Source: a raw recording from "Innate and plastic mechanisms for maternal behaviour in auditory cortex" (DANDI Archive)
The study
Virgin female mice can learn to retrieve isolated pups while co-housed with a mother and litter. The authors image calcium in excitatory or inhibitory auditory cortex neurons while playing pure tones, pup distress calls, or calls morphed to be faster or slower, and ask how much sensitivity to calls is innate and how experience and oxytocin affect it.

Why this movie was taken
It is one of many recordings, made to compare sound responses across stages of co-housing. Mouse NV54 (C57BL/6 virgin female) was tested for retrieval every 12 h; sessions are listed at baseline, first retrieval, 24 h later and 6 days later. This is the 24 h session, with pure tones in half-octave steps; sound times are not stored. One grey panel shows in vivo two-photon imaging of a calcium indicator (type not recorded) in excitatory neurons; a cell brightens as calcium rises with firing. Frames are 0.256 s apart; the 59.14 s clip comes from raw frames 384-617 of 1450. A 3-frame running mean (0.8 s) blurs fast changes. Contrast is fixed, gamma 0.7; motion and bleaching are uncorrected. Scale and orientation are unknown. The excerpt was not chosen for its content and may be uneventful.

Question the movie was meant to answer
Do excitatory neurons change brightness while tones are played, and if so which cells, when and how strongly?

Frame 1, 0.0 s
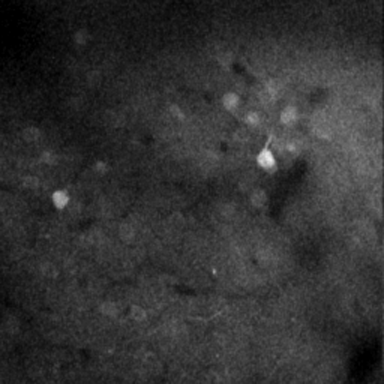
Excitatory neurons of auditory cortex lie here in a living mouse, embedded in a haze of labelled dendrites and axons (neuropil) and threaded by vessels, probably the dark unlabelled band and patches. Tones reach such cells through the cochlea, brainstem and auditory thalamus. Spikes then open voltage-gated calcium channels, calcium binds the indicator, and the soma brightens within a fraction of a second and fades over about a second or longer as pumps clear the ion. In mouse auditory cortex generally, responses are sparse and variable: a given tone drives few cells, and local inhibition soon curtails their firing. The recording asks which neurons respond, one day after this virgin female first retrieved pups.

At this moment most somata are barely brighter than the neuropil, as expected for cells firing little. Two stand out: one beside the dark band, with a process that is probably a proximal dendrite, and another isolated across the field. A small group near the first is moderately bright. A single frame cannot separate firing from heavy indicator expression, and evenly filled somata like these two may be overexpressing cells with indicator in the nucleus, which often respond weakly. Only brightening and decay against each cell's own baseline would reveal activity.

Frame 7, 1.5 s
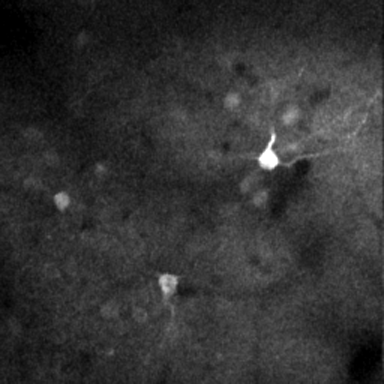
Several excitatory neurons fire within the first second, in tissue that stays at the same depth. The neuron beside the dark band climbs from about 0.8 s until most of its soma saturates, and fine dendrites appear far from it. That is what a spike burst gives when action potentials spread back into the dendrites and open calcium channels there. A second neuron, beside a small dark vessel, is barely visible at the start. Its fluorescence rises about fourfold by 1.5 s, as a ring with a process below it, because calcium rises in cytoplasm and dendrite while the nucleus stays dimmer. Two faint somata below the first neuron brighten together with it.

Other cells clear calcium over the same second. One member of the moderately bright group dims, the isolated neuron slowly loses signal, and a thin neurite and a bright spot fade. The small vessels and two dim somata near the second neuron keep their outlines, so cells in the same plane move in opposite directions, which refocusing would not easily produce. The brain slips sideways slightly near 0.5 s, but by far less than a soma's width. A tone could be the trigger, but its timing is unknown.

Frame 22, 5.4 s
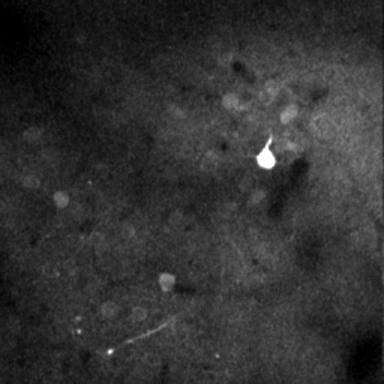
The neurons that fired are now clearing calcium at different rates. The neuron beside the small vessel peaks near 2.8 s and then falls exponentially, with a time constant of about 1.6 s, while its process fades first, as thin dendrites with a large surface for pumps would. Its ring fills in during the fall. Calcium leaving the cytoplasm faster than the nucleus would give that look without any change of depth. The neuron beside the dark band stays saturated, so its decay is hidden, yet its side dendrites fade steadily after about 3 s. The two faint somata below it peak near 2-2.6 s and fade too.

New activity starts elsewhere. A compact body touching the ring-shaped group neuron flashes near 3.8 s and is nearly gone a second later. From 4.6 s a thin process ending in a bright spot, with two further spots nearby, lights up and peaks near 5.1 s. It rises while the vessel neuron is falling, so it probably belongs to another cell.

The neuropil brightens by a few per cent in most of the field, and about 11% at most, near 4 s, a hint of a shared input. No tone time is known.

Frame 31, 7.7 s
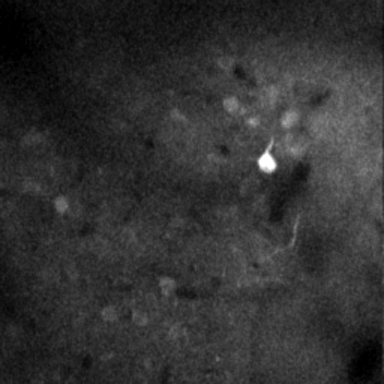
Small neurites and cell bodies light up one after another, which fits brief firing in different neurons sharing one plane. The body touching the ring-shaped group neuron flashes a second time, peaking near 6.1 s and decaying with a time constant of about 1 s. A separate patch between it and the neuron beside the dark band starts at about 6.7 s and peaks near 7.4 s. A process below the dark band brightens over the same second. The spot-tipped neurite fades by 6.7 s, leaving its tip a little longer, probably because calcium clears unevenly along it.

The vessel neuron continues its smooth decay and has lost most of its signal. The isolated neuron also keeps dimming slowly. Near 7.7 s the brain slips sideways by about a quarter of a soma's width and blurs briefly, so vessels and somata shift together. That movement cannot create a flash in one cell and not in its neighbours.

The neuron beside the dark band only begins to leave saturation, so calcium clearance is just becoming readable there. No tone response can be assigned.

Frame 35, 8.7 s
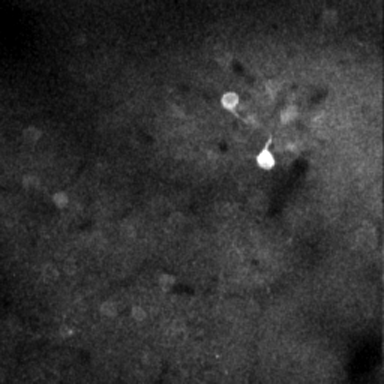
The ring-shaped neuron in the moderately bright group fires. This is a different cell from the one beside the small vessel, which is still decaying across the field. Its soma fluorescence doubles between 7.9 and 8.7 s, as a ring around a dimmer nucleus, and by 8.4 s a process appears beneath it and reaches toward the neighbouring patch. Soma and process brightening together fits spikes that raise calcium in the cytoplasm and spread into a dendrite.

Before the burst this cell was an evenly filled disc, so its nucleus probably contains indicator as well. The ring then appears because cytoplasmic calcium rises before nuclear calcium does. The rise goes on after the sideways slip of the brain has reversed by about 8.4 s, and the patch fades while the soma brightens, so motion does not explain it.

The neurite below the dark band has nearly gone, as after a brief transient, and a small spot far from these cells begins to brighten. The neuron beside the dark band is still largely saturated, and the isolated neuron stays dim. Activity is confined to few cells, and no tone time is known.

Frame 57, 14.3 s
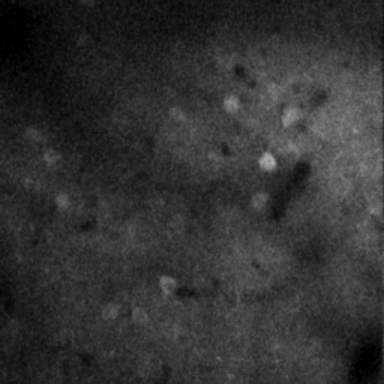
The neuron beside the dark band is clearing calcium. It leaves saturation at about 9-10 s and falls smoothly, with a time constant near 5 s, keeping its shape and its upward dendrite to 13.3 s. Its nucleus stays brighter than its rim, so slow nuclear calcium may stretch the decay. The ring-shaped group neuron also dims, from its peak near 8.7-9 s, and fills in to a disc.

The neuron beside the small vessel fires again. It rises sevenfold above background from 11.0 s, as a ring with a branched process, peaks near 12.3 s and has lost more than half of this by 14.3 s. The brain slips sideways near 11.3 s, but the cell peaks after the tissue has returned, and its two dim neighbours then look the same as before. The small body touching the group neuron brightens at the same time.

The spot-tipped process lights up a second time, at 9.7-10.5 s, along the same path as before. The vessel neuron is near baseline then, so the process is not its dendrite. A branched neurite near 11 s and a soma across the field at 11.5 s add brief events. No tone time is known.

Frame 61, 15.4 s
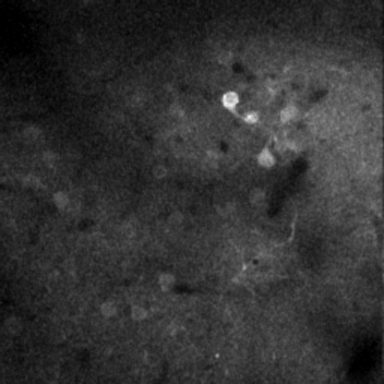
The ring-shaped group neuron fires a second burst. Its soma fluorescence more than doubles between 14.6 and 15.4 s, again as a bright ring around a darker nucleus, and its process reappears. The nucleus of this cell is as bright as its rim or brighter at rest, so the ring marks the moment when cytoplasmic calcium leads nuclear calcium. The patch at the end of the process brightens too, and keeps rising to 15.4 s. It faded during this neuron's earlier burst, which suggests a separate cell that happens to be active now, perhaps through shared input.

The neuron beside the dark band continues its slow decay. Its upward dendrite looks clearer than at 14.3 s, because the brain had slipped sideways then and blurred fine processes. The vessel neuron also keeps fading smoothly, with its outline and neighbours in view, as calcium clearance would give.

The neurite below the dark band and a branched neurite beyond it, both seen earlier, light up again along the same paths from about 15.1 s, so the same fibres are probably firing repeatedly. A faint ring-shaped soma appears across the field. No tone time is known.

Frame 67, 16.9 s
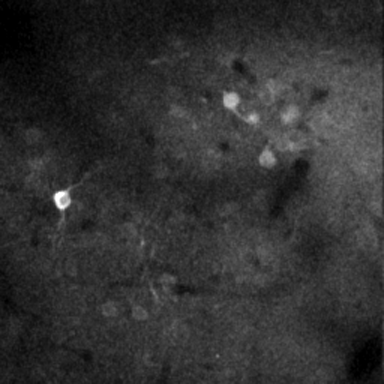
The isolated neuron across the field fires strongly. It is a dim, evenly filled disc until about 15.9 s. From 16.1 to 16.9 s its fluorescence rises about fourfold, to a bright ring around a darker nucleus, and dendrites appear above and below the soma. Spikes that raise calcium in the cytoplasm and invade the dendrites explain this pattern. The rise continues steadily through a small sideways slip of the brain near 16.4 s, and the somata around it change little.

Its nucleus was as bright as the rim at rest and becomes dark by comparison only during the rise. The indicator is therefore probably present in the nucleus, as the first note suggested, and nuclear calcium lags behind. The cell still responds strongly.

The ring-shaped group neuron loses part of its signal after its burst and fills in, and the patch beside it peaks near 15.6 s and falls. The neurite below the dark band fades while thin neurites near the small vessel flicker on at 15.9-16.6 s; these are probably other active fibres. Each rise and fall belongs to one cell or process. A link to a tone remains unknown.

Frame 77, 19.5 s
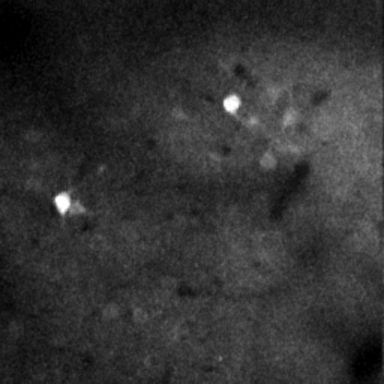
The ring-shaped group neuron fires a third, larger burst on top of the calcium left from the second. From 17.7 s its soma more than doubles within a second and saturates by about 18.4 s, with a strong process below. The patch at the end of that process falls during the rise, which again suggests that it belongs to another cell. Bursts near 8.7, 15.4 and 18.4 s make this cell repeatedly active. The gaps are irregular, and no tone times exist to compare them with.

The isolated neuron saturates by about 17.4 s. Its dendrites spread widest at 17.4-17.7 s and are nearly gone by 18.9 s, while the soma remains bright and evenly filled. Thin dendrites clear calcium faster than a large soma, and the nucleus fills and empties slowly, so this order is expected after a burst. A dimmer neighbour brightens from about 17.7 s, probably a separate neuron becoming active.

Short neurites beyond these cells appear and vanish within a second or two. Vessels, and the two dim somata near the small vessel, keep their outlines, so these are best read as brief activity in other fibres.

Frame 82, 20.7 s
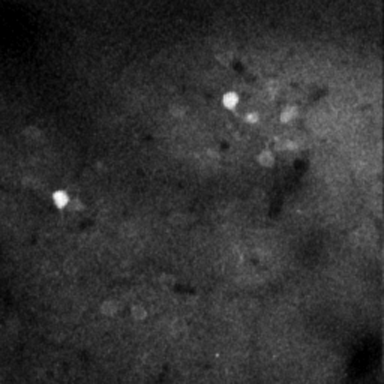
The ring-shaped group neuron and the isolated neuron are beginning to clear calcium after their bursts. Both leave saturation and dim slightly between 19.5 and 20.7 s, and both are now evenly filled discs. Their nuclei are brighter than their rims, as expected if cytoplasmic calcium falls first. The process beneath the group neuron remains visible, so the fall is seen with the cell's outline intact.

The patch at the end of that process rises again by itself, peaking near 20.2 s while the soma falls. This is the clearest sign so far that it is a separate neuron or a piece of one. A short neurite beyond the dark band flashes at about 20.2 s.

The neuron beside the dark band has lost most of its net signal in one continuous decline since about 9 s, with its soma in place throughout. That course fits calcium clearance after a long or strong burst. Its upward dendrite is faint and blurs whenever the brain slips sideways, as near 19.5 s, so its coming and going says little about calcium. No tone link is established.

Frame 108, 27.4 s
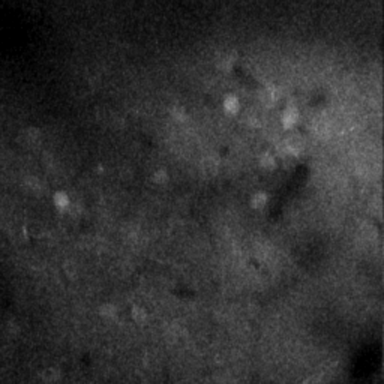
The ring-shaped group neuron and the isolated neuron clear their calcium over many seconds. Both fall from near saturation with a time constant of about 5 s, about three times slower than the vessel neuron's 1.6 s. In each the nucleus becomes clearly brighter than the rim, so slow nuclear calcium probably stretches the decay. Heavy calcium buffering by the indicator or some continued spiking could add to it. A moderately bright group member and two dim ring-shaped somata near the small vessel hold steady throughout, so the tissue has not left focus.

Other neurons start firing. A soma further along the dark band brightens from about 22 s, peaks near 24.5 s and shows a second rise near 26 s. A ring-shaped soma at the far edge of the field rises and falls within two seconds around 25.6 s, with a decay near 1 s. Another ring-shaped soma in mid-field emerges at about 26.5 s. The patch near the group neuron fades, as does the isolated neuron's dim neighbour.

At 27.4 s many outlines soften at once because the brain slips sideways. No tone time is known.

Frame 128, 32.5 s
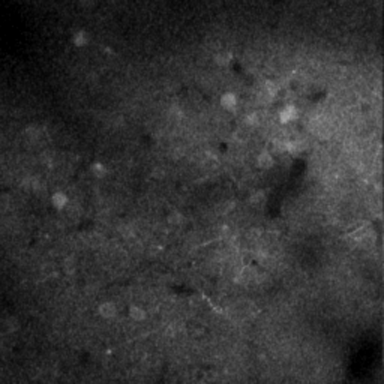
The soma further along the dark band fires again, its largest rise so far, peaking near 28.4 s and then decaying until it is nearly lost by 32.5 s. Its vessel and its neighbours keep their appearance, so calcium clearance is the simplest reason for the fall. The mid-field ring-shaped soma also brightens a second time, near 28.9 s, and a bright-spotted small cell near the isolated neuron becomes active from about 28 s.

Branching neurites beyond the band light up at 27.4-28.7 s and are gone by 30 s, which suits a brief burst invading a dendrite or axon. A distant soma rises about threefold from 30.7 s and begins a slow decay by 32.5 s. At about 32.3 s a beaded process, perhaps an axon with boutons, and several other thin segments brighten almost together, as branches of a single active neuron would.

The neuron beside the dark band is near its floor, and the group neuron and isolated neuron lose only a little more signal. After 31 s the neuropil rises by several per cent across much of the field, which may reflect input shared by many fibres. No tone time is known to compare with it.

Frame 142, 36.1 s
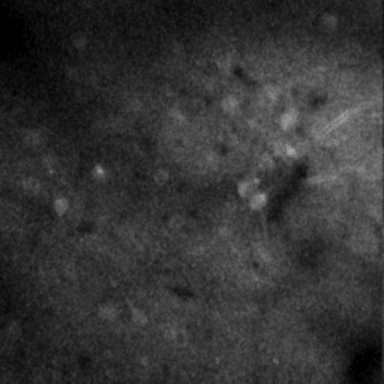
A patch of somata or thick dendrites at one end of the dark band gives a brief, clean calcium transient. It brightens from 33.8 s, nearly triples its signal above background by 34.8 s, and is back close to baseline by about 36 s. The bright soma and dimmer cell next to it hold steady. A one-second rise and quick decay suit a short spike burst followed by clearance.

The beaded process and several thin segments peak together near 33.0 s and are gone by about 34.6 s. Their shared timing suggests one neuron whose branches thread the plane. The small bright-spotted cell near the isolated neuron reaches its highest level so far near 34.6 s. Neuropil stays up to about 10% brighter than before, so background activity in fibres is probably raised.

From 35.8 s two somata further along the band brighten side by side, with long neurites beyond the band. The lower one was active earlier and is in its old position, so this is renewed firing. Both rise as the brain slips sideways, near 36.4 s, but they more than double while other cells do not. No response can be tied to a tone.

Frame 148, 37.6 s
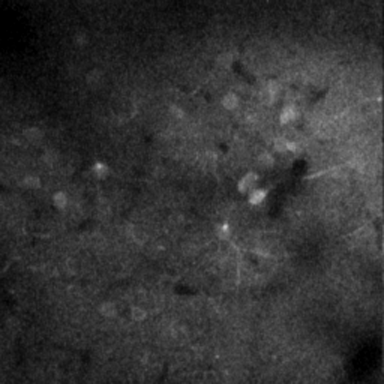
The paired somata beside the dark band reach the top of their burst and begin to clear calcium. The upper one peaks near 36.6 s, as a ring around a dim nucleus, and the lower one near 37.1 s; both then fall. Two long neurites beyond the band brighten with them, so they may be their processes or fibres driven at the same time. They fade on the same course.

A small neuron below the pair then fires. A short branch brightens faintly from about 36.9 s, and by 37.6 s a bright spot with a faint body and radiating dendrites has joined it, nearly tripling in fluorescence. The branch appears slightly earlier than the body, but the difference is close to the time resolution, so soma and dendrites may rise together, as back-propagating spikes would make them. The same spot gave a much weaker flash near 33 s. It lies far from the earlier spot-tipped process and is another cell.

Vessels and the steady somata stay in register, apart from the sideways slip near 36.4 s. These are cell-specific transients, and no tone time is known.

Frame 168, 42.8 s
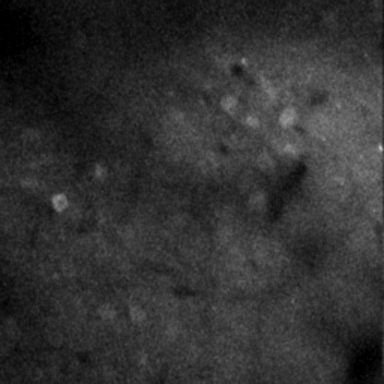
The ring-shaped group neuron fires again, more weakly than before. Its soma brightens between 37.8 and 38.4 s, as a ring with a process beneath it, and falls back over about two to three seconds. The ring fills in as it fades. This is the same sequence as in its earlier bursts: cytoplasm and dendrite first, then a slower nucleus.

The cells that fired before it clear their calcium. The paired somata decay smoothly, the upper with a time constant of about 2.5 s, and are dim by 42.8 s. The small branching neuron peaks near 37.9 s and fades with a time constant of about 1.4 s. Its body and branches fade together in place, as expected for clearance.

The patch near the group neuron has its own transient, peaking near 42.2 s while the group neuron stays at baseline, which confirms that it is a separate active element. A bent neurite beyond the band flashes at the same time. By 42.8 s the isolated neuron becomes a brighter ring than at 42.2 s, so calcium may be starting to rise in its cytoplasm, although the brain also slips sideways then. No tone link is established.

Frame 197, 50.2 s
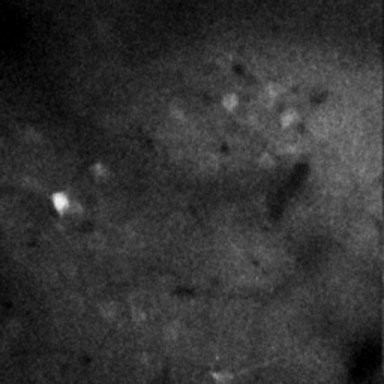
The isolated neuron fires a second strong burst and then keeps firing. Its ring brightens from 42.8 s and saturates around a darker nucleus by about 44 s, with dendrites above and below, while nearby somata change far less. The dendrites shrink by 45.3 s and the nucleus fills. The soma loses about a third of its signal by 46.4 s, rises again at about 47.5 s, and stays high to 50.2 s. Clearance alone cannot make a signal climb again, so renewed spiking is the likely reason for the long plateau. A dimmer neighbour brightens from about 48.5 s.

The ring-shaped group neuron fires near 47.6 s, as a ring with a short process. Its net signal rises about fourfold and has lost nearly half of this by 50.2 s. A soma with a long dendrite at the edge of the field flashes near 49 s and decays with a time constant of about 1 s, soma and dendrite together, which is typical of a short burst in a cell without a slow nuclear signal. Neurites beyond the band flash near 45.3 s. None of these events can be tied to a tone.

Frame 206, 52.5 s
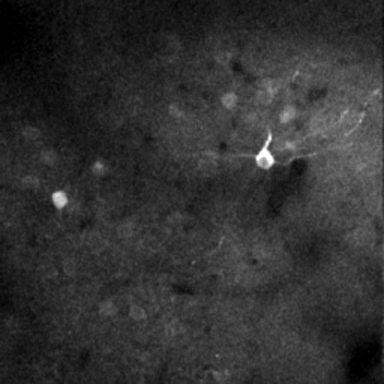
The neuron beside the dark band fires its second strong burst, after a long silence. Its soma was faintly in view at 50.2 s, in the same place as in the opening seconds. From about 51.5 s it becomes a ring around a dim nucleus, its fluorescence more than triples within a second, and parts of the soma saturate by about 52.5 s. The upward dendrite brightens with it and the long side dendrites reappear along their old paths. Action potentials spreading back into the dendrites would raise calcium throughout the cell in this way.

The moderately bright somata nearby hold steady and the vessels keep their outlines, so the rise belongs to this cell. Its nucleus is darker than its rim during the rise, although at rest it was at least as bright, which again shows cytoplasmic calcium leading nuclear calcium.

The isolated neuron ends its plateau and begins to fall after about 51.7 s, evenly filled, while its neighbour fades. Short neurites flash elsewhere, beyond the band and between cells, and are probably other active fibres. No tone time is known.

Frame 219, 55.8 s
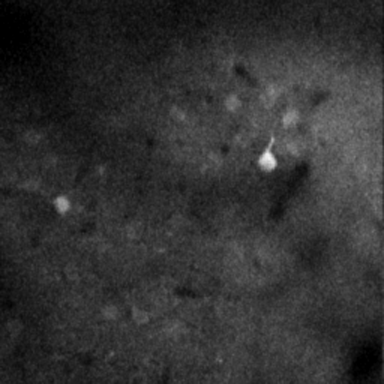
The neuron beside the dark band peaks near 53.5 s and starts to clear calcium. Its dendrites peak and fall first: the side dendrites are nearly lost by 54.8 s, while the upward one thins but persists. The soma dims more slowly and becomes an evenly filled disc by 55.8 s, its nucleus now brighter than its rim. Fast clearance in thin dendrites and slow nuclear calcium would give this order. Two moderately bright neighbours stay steady, so the fall belongs to this cell.

A neighbouring neuron fires briefly. It appears from 53.8 s as a thin ring around a dark nucleus, peaks near 54.5 s and decays with a time constant of about 0.6 s, the fast course of a cell whose nucleus holds little indicator.

At about 54 s the beaded process and thin segments that lit together near 33 s light together again, in the same places. Such a repeat suggests branches of one neuron firing twice, or a group driven by the same input. Other neurites flash beyond the band at nearly the same moment. The isolated neuron keeps clearing calcium. No tone link is established.

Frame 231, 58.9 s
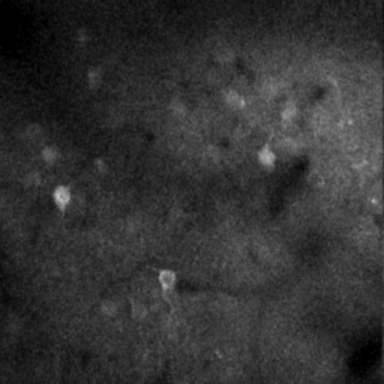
The neuron beside the small vessel is probably firing again at the end of the clip. Its soma is a faint ring from about 57.3 s. After 58.1 s it brightens sharply, to about two and a half times its former level by 58.9 s, around a still-dim nucleus, with a winding process below. The two dim somata beside it change by only a few per cent. This cell fired near 2.8 and 12.3 s with the same ring and process, so repeated bursts fit. The small body touching the ring-shaped group neuron rises with it, as it did near 12 s, which hints at shared drive.

Earlier, a distant soma fires: it nearly triples from 56.8 s, peaks near 57.6 s and is fading by 58.1 s. The isolated neuron begins a new rise after 58.1 s.

The brain slips sideways from about 58.4 s, by more than at any earlier time, and blurs fine processes; the upward dendrite of the neuron beside the dark band nearly disappears for this reason. That neuron otherwise continues its slow clearance. Movement may also distort the new rises, so they are less secure than earlier bursts. No tone time is known.

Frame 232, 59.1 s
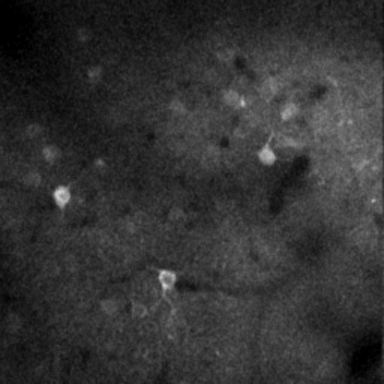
The neuron beside the small vessel is still gaining calcium as the clip ends. Its soma brightens by about a further 20% in this quarter second, as a firm ring above a process that visibly forks, while the dim somata beside it change by only a few per cent. The isolated neuron rises by a similar fraction, its ring sharpening and a thin upper process appearing, and so does the small body touching the ring-shaped group neuron. Three separate places climbing together hints at shared input, or at a brain state common to them.

Vessel edges also become crisper as the blur of the sideways slip eases, and a steady soma of the group gains about 9%. Part of each rise may therefore be recovered sharpness, but it is unlikely to be all of it.

The neuron beside the dark band regains its upward dendrite, so the loss at 58.9 s was blur. Its soma remains well below its saturated level, as calcium clearance after its burst would leave it.

The clip ends with new rises whose decays cannot be followed, and none can be assigned to a tone.

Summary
Excitatory neurons of auditory cortex receive tone-driven input through the thalamus. Spikes open calcium channels, the indicator brightens, and clearance dims it. Here single cells and thin processes brightened at separate times, usually within about a second, and most then faded along smooth decays. A moderately bright soma and two dim somata near the small vessel stayed steady, and the inactive tissue kept the same appearance throughout. The brain slipped sideways every 3-4 s, by up to about a quarter of a soma's width, and usually returned, so most of the changes are best read as calcium transients and not as new depths.

The neuron beside the dark band was saturated from about 1.5 s, decayed from about 9 s to its floor by the mid-twenties, and fired again near 52-53 s. The neuron beside the small vessel peaked near 2.8 and 12.3 s and was rising at the end. The ring-shaped group neuron, a different cell, peaked near 8.7, 15.4, 18.4, 38.4 and 47.6 s. The isolated neuron fired from 16.1 s and again from 42.8 s, held a plateau with a second rise near 47.5 s, and was rising at the end. Briefer transients came from a soma along the band (24.5 and 28.4 s), a pair of somata there (36.6-37.1 s), a patch at the band's end (34.8 s), a small branching neuron (37.9 s), an edge neuron (49 s) and several ring-shaped cells.

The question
Yes for brightness changes, but no for tones. Individual excitatory neurons brightened strongly: about fourfold or more above their own low levels in the isolated neuron and the neurons beside the band and the vessel, and about threefold in the group neuron. Saturation makes several of these lower limits. Most cells changed little at any moment, and different cells fired at different times. The neuropil also brightened slightly across much of the field, by up to about 10%, near 4 s and 31-38 s. No change can be called a tone response, tuned or otherwise, because sound times are missing; spontaneous firing would look the same. The rises in the last second are the least secure, because they coincide with the largest slip and their decay is not seen.

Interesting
1. The four brightest neurons show the nucleus lagging. Three of them look evenly filled at rest, become rings while rising, then fill in, and decay with time constants near 5 s; the vessel neuron and briefer ring-shaped cells decay in about 0.6-1.6 s. Indicator inside the nucleus, where calcium changes more slowly, is a probable reason. Nucleus-filled cells have been linked to high or long GCaMP expression and weaker sensory responses (PMC9699699, PMC5904127), yet these respond strongly here. Confidence is moderate. A nuclear label with faster imaging, or cell-attached recording, would test it.

2. A beaded process and several thin segments lit together near 33 s and again near 54 s in the same places, and a spot-tipped process did so near 5 and 10 s. Branches of one neuron firing repeatedly, or fibres sharing an input, would do this. Confidence is moderate that these are repeats, low on which explanation holds. Sparse labelling or tracing would decide.

3. The sideways slips came at fairly regular intervals, 3.5 ± 0.8 s. Tones can trigger whisker movements with whole-body twitches in head-fixed mice (PMC13326863), so they might mark tones, or be spontaneous. The steepest calcium rises were no more common near slips than chance. Confidence is low. Sound times and a camera on the animal would settle it.

